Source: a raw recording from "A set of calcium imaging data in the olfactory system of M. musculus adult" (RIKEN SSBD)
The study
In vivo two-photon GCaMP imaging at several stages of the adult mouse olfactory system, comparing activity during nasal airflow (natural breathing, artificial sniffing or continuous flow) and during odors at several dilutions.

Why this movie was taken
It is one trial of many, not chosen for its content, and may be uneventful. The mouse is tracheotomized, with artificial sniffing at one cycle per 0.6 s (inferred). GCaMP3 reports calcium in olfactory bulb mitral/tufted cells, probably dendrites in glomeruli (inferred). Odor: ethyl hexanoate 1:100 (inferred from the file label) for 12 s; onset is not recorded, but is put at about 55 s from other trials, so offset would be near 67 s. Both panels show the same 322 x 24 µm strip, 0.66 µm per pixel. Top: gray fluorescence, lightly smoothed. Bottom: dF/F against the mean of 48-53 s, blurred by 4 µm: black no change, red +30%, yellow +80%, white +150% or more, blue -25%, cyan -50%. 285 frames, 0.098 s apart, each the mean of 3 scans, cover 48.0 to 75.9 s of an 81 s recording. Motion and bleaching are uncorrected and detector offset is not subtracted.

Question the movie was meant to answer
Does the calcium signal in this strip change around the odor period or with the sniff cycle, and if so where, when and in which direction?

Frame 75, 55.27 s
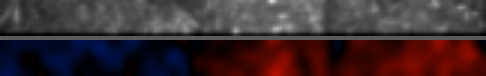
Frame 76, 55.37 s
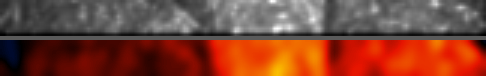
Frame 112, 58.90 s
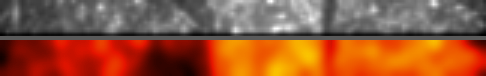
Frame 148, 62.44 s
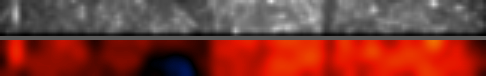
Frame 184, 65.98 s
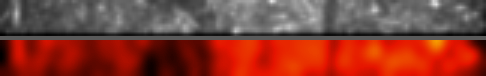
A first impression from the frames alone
One glomerulus-like territory responds strongly, then switches between high and low for over a second while its neighbors pulse with every sniff. Seen: after a first peak near +75% (55.66 s) this neuropil falls to about +7% by 56.94 s while its neighbors stay strongly excited. It later returns as a unit, most clearly at about +44-56% from 64.6 to 65.4 s, including during the neighbors' lows, then drops again. Field-wide focus or brightness changes cannot do this. The repeat trials cited in the summary put its waves at different times, while its neighbors reproduce closely. Inference: a state internal to this glomerulus, such as dendritic self-excitation (spilled glutamate, gap junctions) alternating with periglomerular inhibition, gates whether steady sensory input is expressed. Variable sensory input or breathing-independent brain state are alternatives.

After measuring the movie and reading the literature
One glomerulus answers sniffs irregularly as neighbors keep time
During a steady smell delivered at a fixed sniffing rhythm, one patch of the mouse olfactory bulb, probably a single glomerulus, responded strongly on some sniffs and weakly on others in all four trials examined, while nearby patches pulsed far more regularly.

The decisive tests could not be run: no axon-terminal recording, axial-motion measurement or drug treatment of this field exists here. What follows is a description with an untested cause.

Under a clocked artificial sniff and steady odor, three zones of this strip pulse regularly every 0.60 s, their rises varying by 12-24%. A fourth zone, about 73 µm wide, does not. In the main movie it starts at +125%, falls to +10% at 56.95 s while two neighbors stay near +100%, and returns as a block to +73-92% at 64.6-65.4 s, through the neighbors' troughs. The observation is correct, except that this bout lasts about 0.9 s.

In 4 of 4 trials the zone's sniff-to-sniff variation exceeds a simulation of regular pulsing plus its own off-odor noise, marginally in T5. The two halves of the zone agree (r 0.91-0.99). In 3 of 4 trials its course cannot be predicted from the other zones, which predict each other well; in T1 it can (R2 0.66). It is not fully private: it shares sniff-by-sniff variation with the adjacent weak zone (mean r 0.39, p 0.0014), but not significantly with the two strong zones. Wave times do not repeat overall, though two trials share a bout near 65 s.

"Switching between high and low" is not supported: response sizes form one hump, by a test that finds simulated switching in 73% of runs. Memory between sniffs beyond indicator decay is marginal, mainly from T1; states of 1.2-1.5 s would usually be missed. Two supports for an intrinsic source failed when tested across all zones and trials: off-odor events are no commoner here than in neighbors, and timing looseness clearly exceeds noise only in T2. A local circuit, private sensory input and shared modulation expressed more strongly here remain open.

Could processing create it? Averaging three scans, smoothing, gamma and a common baseline act on the whole strip and would not make one zone rise while neighbors fall. Indicator decay does merge strong sniffs into waves. The 24 µm strip samples one plane, so the rest of the glomerulus may differ, and axial motion is disfavored by stable texture but not measured.

The nearest opened paper reports diverse glutamate and calcium response patterns among glomeruli over repeated inhalations. Left as new, in what I could read, is irregular, non-repeating responding of one glomerulus-like zone under fixed sniffing. The source paper was unavailable. All evidence is one zone, one odor, four trials, probably one animal; that it is a single glomerulus of mitral/tufted dendrites is inferred.

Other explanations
Probabilities overlap and are judgments.
1. Regenerative glomerulus-wide events (long-lasting depolarizations), the reader's mechanism: about 25%. For: the whole zone moves together. Against: one-component distribution; bout of 0.9 s. Two items I first counted for it failed: off-odor events are no commoner in Z (2 upward in 53.6 s) than in B (2) or D (2), and timing looseness exceeds simulated noise clearly only in T2 (0.15 vs 0.07), not T1 (0.08 vs 0.12) or T4 (0.11 vs 0.14), and is at the limit in T5 (0.06 vs 0.06).
2. Variable sensory input to this glomerulus alone: about 25%. Pump or odor-delivery variation as sole cause is unlikely because B, D and W are regular; uneven delivery to one receptor's cells, or a nonlinear threshold on small input variation, is open.
3. Shared modulation (brain state, centrifugal, or a common input) expressed more strongly in Z: about 25%. For: Z-W mean r 0.39, p 0.0014; T1 Z-B r 0.63. Against: Z-B and Z-D not significant overall; R2 near or below zero in 3 of 4. Optical spread from adjacent Z into W could also produce Z-W correlation and was not separated.
4. Lateral inhibition by neighbors: about 10%; no consistent negative correlation.
5. Motion, focus or processing: about 5%. Sharp zone edges and opposed behavior in the same frames argue against; axial motion not measured, and texture correlation rises with Z.

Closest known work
Nearest opened: PMC8059884, imaging glutamate and calcium in mitral/tufted dendrites over repeated inhalations. Same: glomeruli in one field differ in adapting or facilitating responses. Differs and left as new: irregular single-trial responses of one glomerulus, not repeating across trials, in the passages read.
PMC3610170 (opened): variability explained by sniffing and correlated across glomeruli in awake mice; here the sniff is clocked and variation is largely confined to one zone.
PMC8578712 (opened): circuit blockers reshape responses to successive inhalations; no single-trial irregularity in passages read.
PMC6709216, PMC8664379, PMC5776129 (opened): long-lasting depolarizations in slices, glomerulus-wide in the first two; a possible mechanism, not shown here.
PMC13116878 (opened): basal fluctuations and functional unity of glomeruli, awake.
PMC5890244, PMC6597857 (opened): sister-cell diversity; inhalation-triggered averages.
Carlson 2000 and Najac 2015 could not be opened.

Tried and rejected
Withdrawn after a check: off-odor events as evidence for an intrinsic source (Z 2, B 2, D 2, W 0 upward events in 53.6 s; Z also 1 downward, D 2 downward), loose timing as evidence (exceeds noise clearly only in T2), and full independence from neighbors (Z-W p 0.0014). Not supported: two-state switching. Not excluded: short carry-over. A permutation null run after detrending gave p 0.12-0.6; the simulation that includes detrending is stricter and marginal, so it is used. Late bout at 65 s: only T2 and T4. Motion, saturation: checks. First registration script failed. Exponential fits to Z's decay were unstable; tau came from B (0.30-0.45 s).

